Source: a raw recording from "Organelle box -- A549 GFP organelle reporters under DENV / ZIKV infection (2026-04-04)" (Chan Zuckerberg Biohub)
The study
Live A549 human lung adenocarcinoma cells, each well carrying one GFP-tagged organelle marker, were imaged in 3D on a spinning-disk confocal every 6 h, in uninfected, Dengue-virus-infected and Zika-virus-infected wells (for this marker, one well and 9 fields each).

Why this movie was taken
It is one field of the Dengue well (D5), part of a systematic collection for comparing organelles across conditions; it was not chosen for what it shows. Left: GFP-tagged PEX3, a peroxisome marker, as a maximum projection that may not span the cells' whole depth; gamma 0.7, fixed contrast, brightest parts can saturate. Right: the same field in label-free phase, one plane, reconstructed from brightfield. Five frames at 0, 6, 12, 18 and 24 h after the first; filming began a few hours after virus was added, dose not given. 0.352 µm per pixel. No channel reports which cells are infected. No bleaching, drift or focus correction was added. Cells can move, divide or detach unseen between frames.

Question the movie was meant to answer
Do the distribution, abundance or brightness of the PEX3-GFP signal, and the cells' number and shape, change over 24 h in a Dengue-exposed well, and does any change differ from uninfected or Zika wells?

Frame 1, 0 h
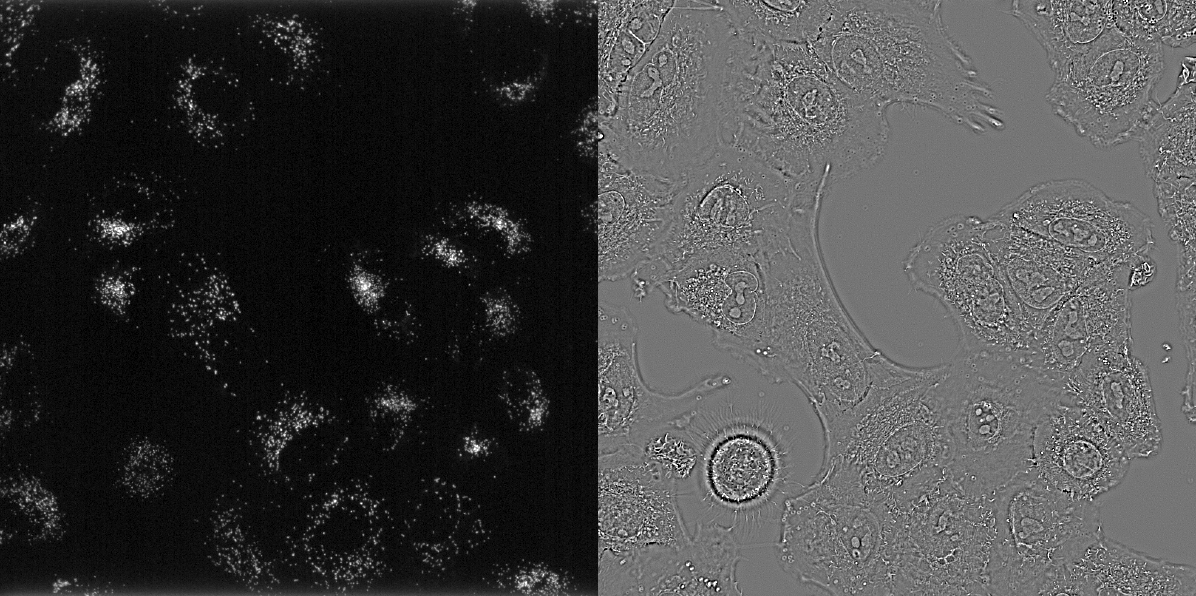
These A549 cells are flat epithelial cells that carry hundreds of peroxisomes, small single-membrane organelles that oxidise very-long-chain fatty acids, help make ether lipids and break down hydrogen peroxide. PEX3 sits in the peroxisomal membrane and docks PEX19, which delivers new membrane proteins, so each PEX3-GFP punctum should be one peroxisome or a tight cluster. In other work, peroxisomes also carry the antiviral adaptor MAVS, and Dengue capsid binds PEX19 and infection lowers peroxisome number, although work on Zika capsid suggests the loss may not depend on that binding (PMC8874546). The movie can therefore test for loss or rearrangement, but nothing here shows which cells are infected.

A few hours after virus addition, most of the population looks healthy. Spread cells form islands with open space between them, extend thin edges and keep clear nuclei and nucleoli. A few small, rough, refractile bodies without PEX3 signal, one near the rounded cell and others at island edges, are probably dead cells or fragments, so a little death is already part of the baseline. Peroxisomes are abundant but arranged differently from cell to cell: many cells gather them in a dense cap or crescent beside the nucleus, probably near the microtubule-organising centre, while others scatter them around an empty nuclear area. One cell has rounded up, held by radiating retraction fibres, with fine, dim puncta spread through its body; its summed signal is close to that of a typical flat cell, so it is probably in mitosis rather than dying. Perinuclear clustering alone cannot be read as infection.

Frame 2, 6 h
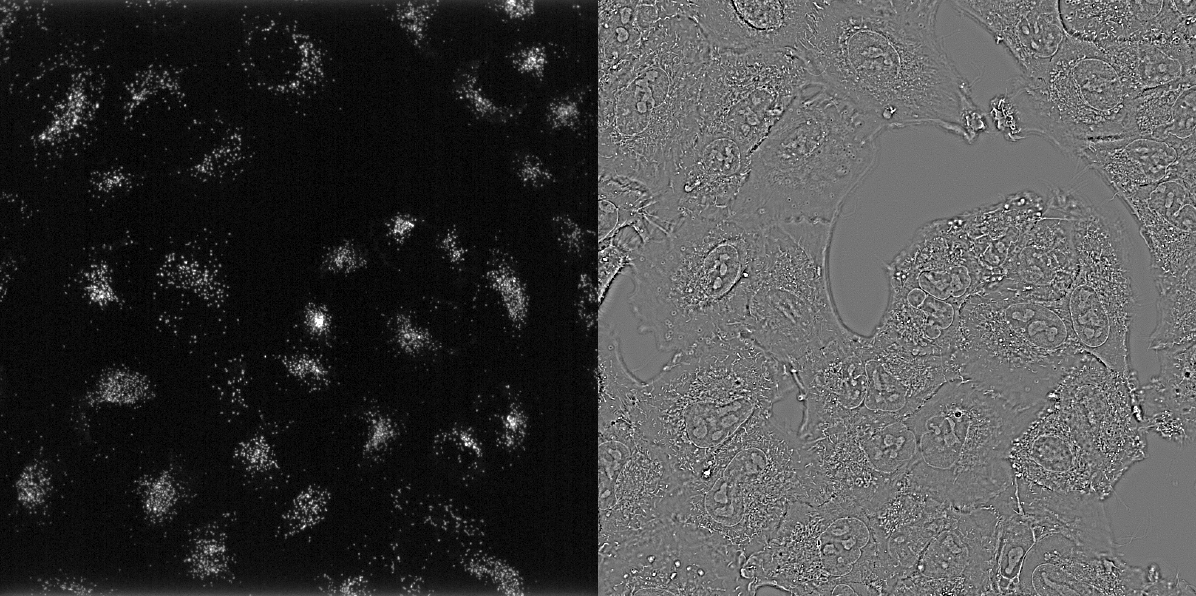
The A549 population is still growing and migrating, with no visible sign of widespread damage. Cells have spread into much of the open space, roughly halving the central gap and joining islands that were separate, and nuclei appear more numerous. The rounded cell is gone and flat, attached cells occupy its place. Two of them carry dense fields of fine PEX3 puncta and may be its daughters, which would fit mitosis, but 6 h is too long to trace them. Rough, refractile bodies sit at the gap's upper edge and beside another island margin; the pair at the gap lacks PEX3 signal, like those at 0 h. They are probably dead cells or fragments, and so few do not mark a new wave of death.

Peroxisomes remain abundant and punctate, with no obvious loss of PEX3-GFP. More cells now hold them in compact patches, and fewer show wide rings, although scattered patterns persist; the typical patch's radial spread has fallen by roughly a tenth, from about 6.7 to 5.8 µm. Crowding could explain this by leaving less cytoplasm to spread through; dynein-driven transport toward the cell centre, or an early viral effect, is also possible. Uninfected wells at similar density are needed to tell these apart. One cell beside the spread group carries only a few, widely spaced, coarse puncta.

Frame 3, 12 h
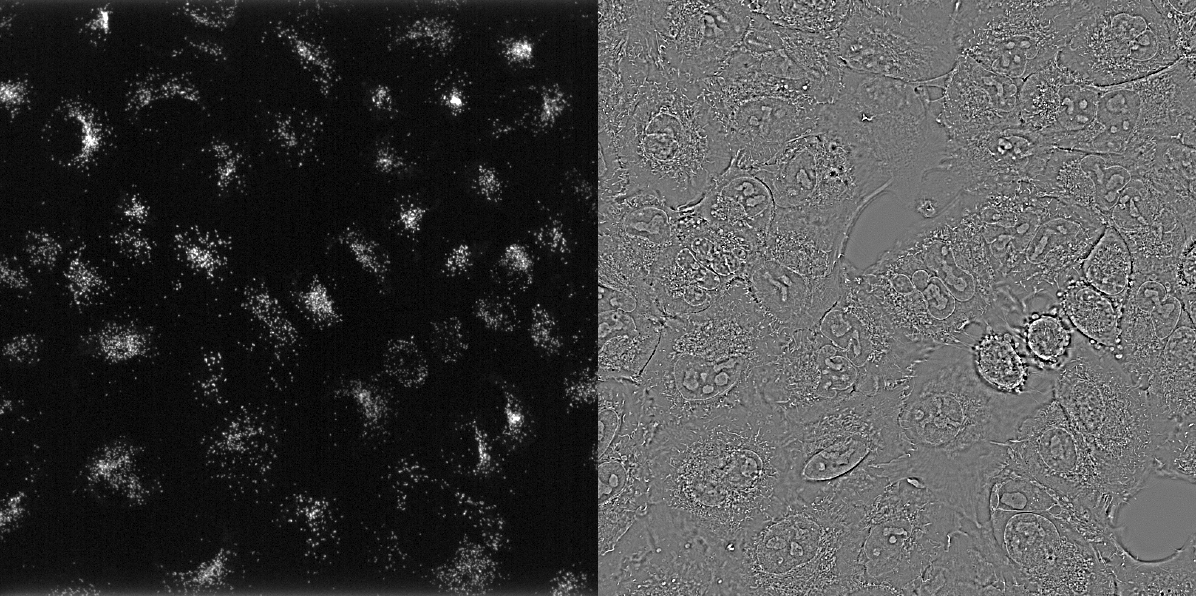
The A549 population is still dividing and closing its open space, so Dengue exposure has not visibly stopped growth in this field. The central gap has shrunk to a small remnant, and the PEX3 clusters, roughly one per cell, are more numerous. Two similar small, rounded cells now sit side by side and are probably daughters finishing division. Both carry dim, fine PEX3 puncta spread through the cell body, like the rounded cell at 0 h, which strengthens its mitotic reading. Together they hold roughly the signal of one typical flat cell, shared about two to one, as expected if one cell's peroxisomes have been split, perhaps unevenly; part of the taller cell bodies may also lie outside the imaged depth. In other work, peroxisomes of dividing HEK293 and HeLa cells gather around the spindle poles, which shares them equally (PMC2633614), whereas an older view is that scatter alone divides them by chance. No polar clusters are evident here, but these cells may be past that stage.

Flat cells keep abundant, discrete peroxisomes. Some hold bright compact clusters, but others show broad crescents around the nucleus or loose scatter, so the shift toward compaction suggested at 6 h is not uniform and has not advanced. Crowding, cell-cycle stage or uneven infection could explain this mix; without an infection marker they cannot be separated.

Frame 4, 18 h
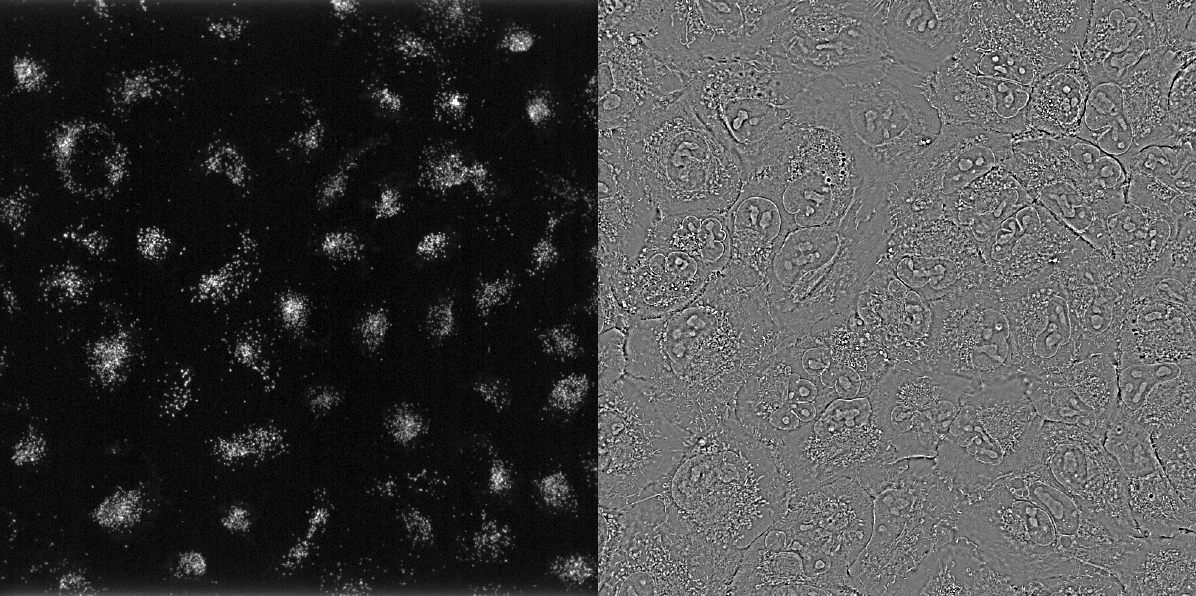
The A549 cells have closed the remaining gaps into a nearly continuous sheet, so growth and spreading continue about a day into Dengue exposure with no visible wave of rounding or detachment. The rounded pair is gone, and flat cells with clear nuclei lie nearby. Two of these, plausibly the daughters though untraceable over 6 h, hold oval PEX3 clusters more tightly packed and brighter than the earlier dim scatter, which would fit peroxisomes regathering as cells re-spread after mitosis. Their summed signal is about twice the pair's, so if they are the same cells, flattening into the imaged depth or peroxisome growth must also contribute.

Across the sheet, more cells now hold peroxisomes in compact, rounded patches, and fewer scatter them widely; typical spread is about 5.2 µm, down from 5.9 µm at 12 h. Resolved puncta remain as abundant as before, so this looks like repositioning rather than loss. Crowding, as cells narrow and thicken, could cause it, but an uninfected field that closed its gaps over the same hours kept its typical spread above 6 µm, at a somewhat lower density, so crowding is not established and a viral effect remains possible. Exceptions persist: one cell still rings its nucleus, and another carries only a few, coarse puncta. Similarly sparse cells sat nearby at 6 and 12 h, so this is not a new depletion.

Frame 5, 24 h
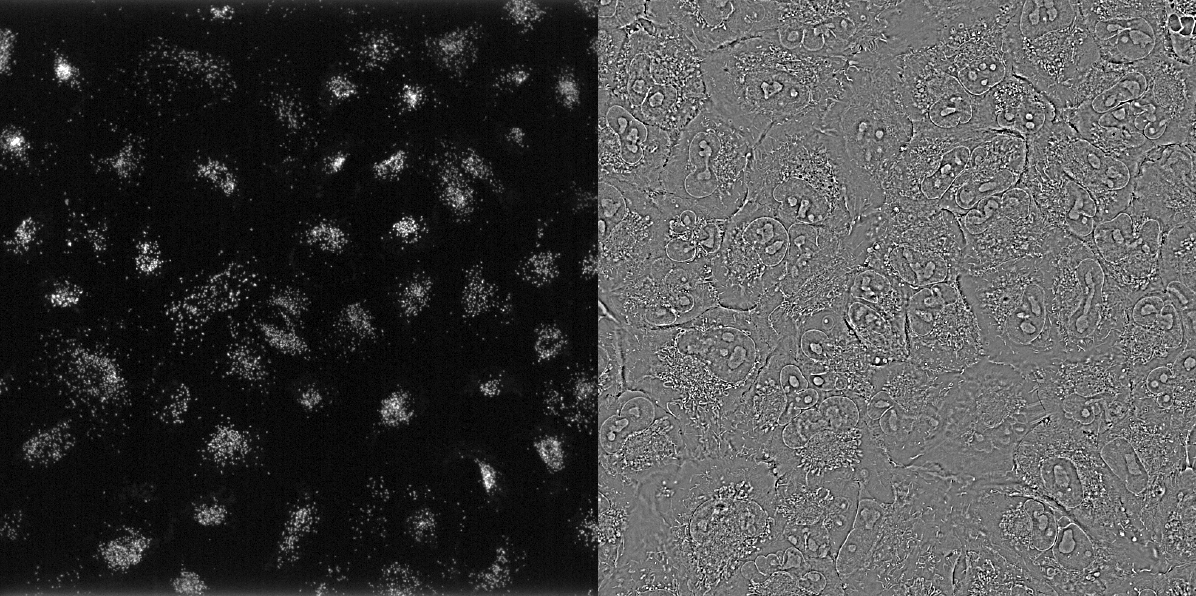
The A549 sheet stays nearly continuous and mostly flat, with clear nuclei and nucleoli and no widespread rounding or loss, so any Dengue cytopathic effect is not obvious here. At the field's upper corner, smooth, clear compartments with thick bright rims are probably swollen vacuoles in, or fluid-filled spaces beside, a stressed cell; the frame cuts it off, so its fate is unknown.

Peroxisomes keep moving within an already crowded sheet, but individual changes roughly cancel. The cell that ringed its nucleus now seems to hold a smaller patch to one side, while a few cells spread discrete puncta broadly and neighbours keep tight patches. Typical patch spread, about 5.1 µm, is essentially that of 18 h, so the population's compaction has levelled off rather than reversed. Open space ran out by 18 h, so a plateau would fit crowding, though it does not prove it; microtubule transport probably moves individual clusters, and patchy infection remains possible. Two adjoining small cells with facing fields of fine puncta could be recent daughters, but no division was caught.

The sparse, coarse peroxisome pattern persists near its 18 h position without clear further emptying, arguing against rapid loss. Overall, PEX3-GFP shows no obvious depletion: the field holds at least as many resolved puncta as at 18 h. Whether its distribution is Dengue-specific requires density-matched uninfected and Zika fields.

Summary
These A549 cells keep hundreds of peroxisomes, which handle lipid oxidation and peroxide breakdown. Kinesin and dynein move them along microtubules in other mammalian cells (PMC5888202) and probably position them here; PEX3-GFP in their membranes marks each as a punctum. At 0 h the cells formed spread islands, with peroxisomes as nuclear caps, rings or loose scatter; one rounded, probably mitotic cell held fine, dim puncta. By 6 h the cells had halved the central gap. By 12 h only a remnant was left, and two rounded neighbours, probably daughters, again showed dispersed puncta. By 18 h the sheet was nearly continuous, and many cells held compact, rounded clusters; brighter clusters near the former pair would fit regathering after mitosis. At 24 h compact clusters persisted beside broad scatter in a few cells, and compaction had levelled off rather than reversed. The population evidently grew, although cells could also migrate in, and there was no widespread rounding, detachment or loss of peroxisomes. Rough, refractile bodies, probably dead cells or fragments, were few and already present at 0 h; clear, vacuole-like compartments at one corner at 24 h were the only late hint of stress.

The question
The movie answers partly. Nuclei and PEX3 clusters became clearly more numerous from 0 to 18 h, and cells went from spread islands to a crowded sheet. Typical peroxisome spread per cluster fell from about 6.7 to 5.2 µm by 18 h and stayed near 5.1 µm at 24 h. PEX3-GFP showed no depletion: resolved puncta rose by about 40%, in step with the clusters, and signal per cluster showed no consistent trend. Clustering hides individual puncta in projection, so these are not true peroxisome counts.

Other fields give a limited comparison. At 24 h typical spread was about 6.3 µm in another Dengue field, 6.1 and 6.9 µm in two uninfected fields and 6.3 µm in one Zika field, and puncta per cluster overlapped between conditions. This field is therefore the most compact of the five, but it is also among the most crowded, and the second Dengue field resembles the controls. With one well per condition and infected cells unmarked, no change can be assigned to Dengue; density-matched fields from several wells are needed.

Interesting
1. Some cells have lobed or multiple small nuclei, seen from 6 h on and notably in the left and lower-central sheet at 18 h and as a petal-like nucleus at 24 h. Lobed and closely paired nuclei also occur in an uninfected field, so faulty mitosis or ordinary A549 aneuploidy seems likelier than a viral effect, though overlapping cells could mimic it. I am moderately sure of the shapes, unsure of the cause. A DNA and lamin stain, with counts in uninfected wells, would test this.

2. A cell with sparse, coarse puncta recurs at neighbouring positions from 6 to 24 h, holding about 20 to 30 resolved puncta without emptying. It lies beside a group of small nuclei at 18 h, but the sparse pattern came before that group was seen, so those nuclei need not be its cause. Uneven inheritance, defective fission or low tag expression could explain it. Its identity across frames is probable, not certain; tracking every 15 min, with PMP70 and catalase staining, would test it.

3. Rounded cells at 0 and 12 h disperse their peroxisomes finely, while neighbouring flat cells cluster them. A rounded pair in an uninfected field includes a cell with similarly dispersed puncta, so this need not involve Dengue. It probably reflects mitotic release from the interphase cell centre, although HEK293 and HeLa peroxisomes gather at the spindle poles (PMC2633614). I am fairly sure of the pattern, less of the mechanism; faster imaging with DNA and tubulin markers, plus dynein inhibition, would test it.

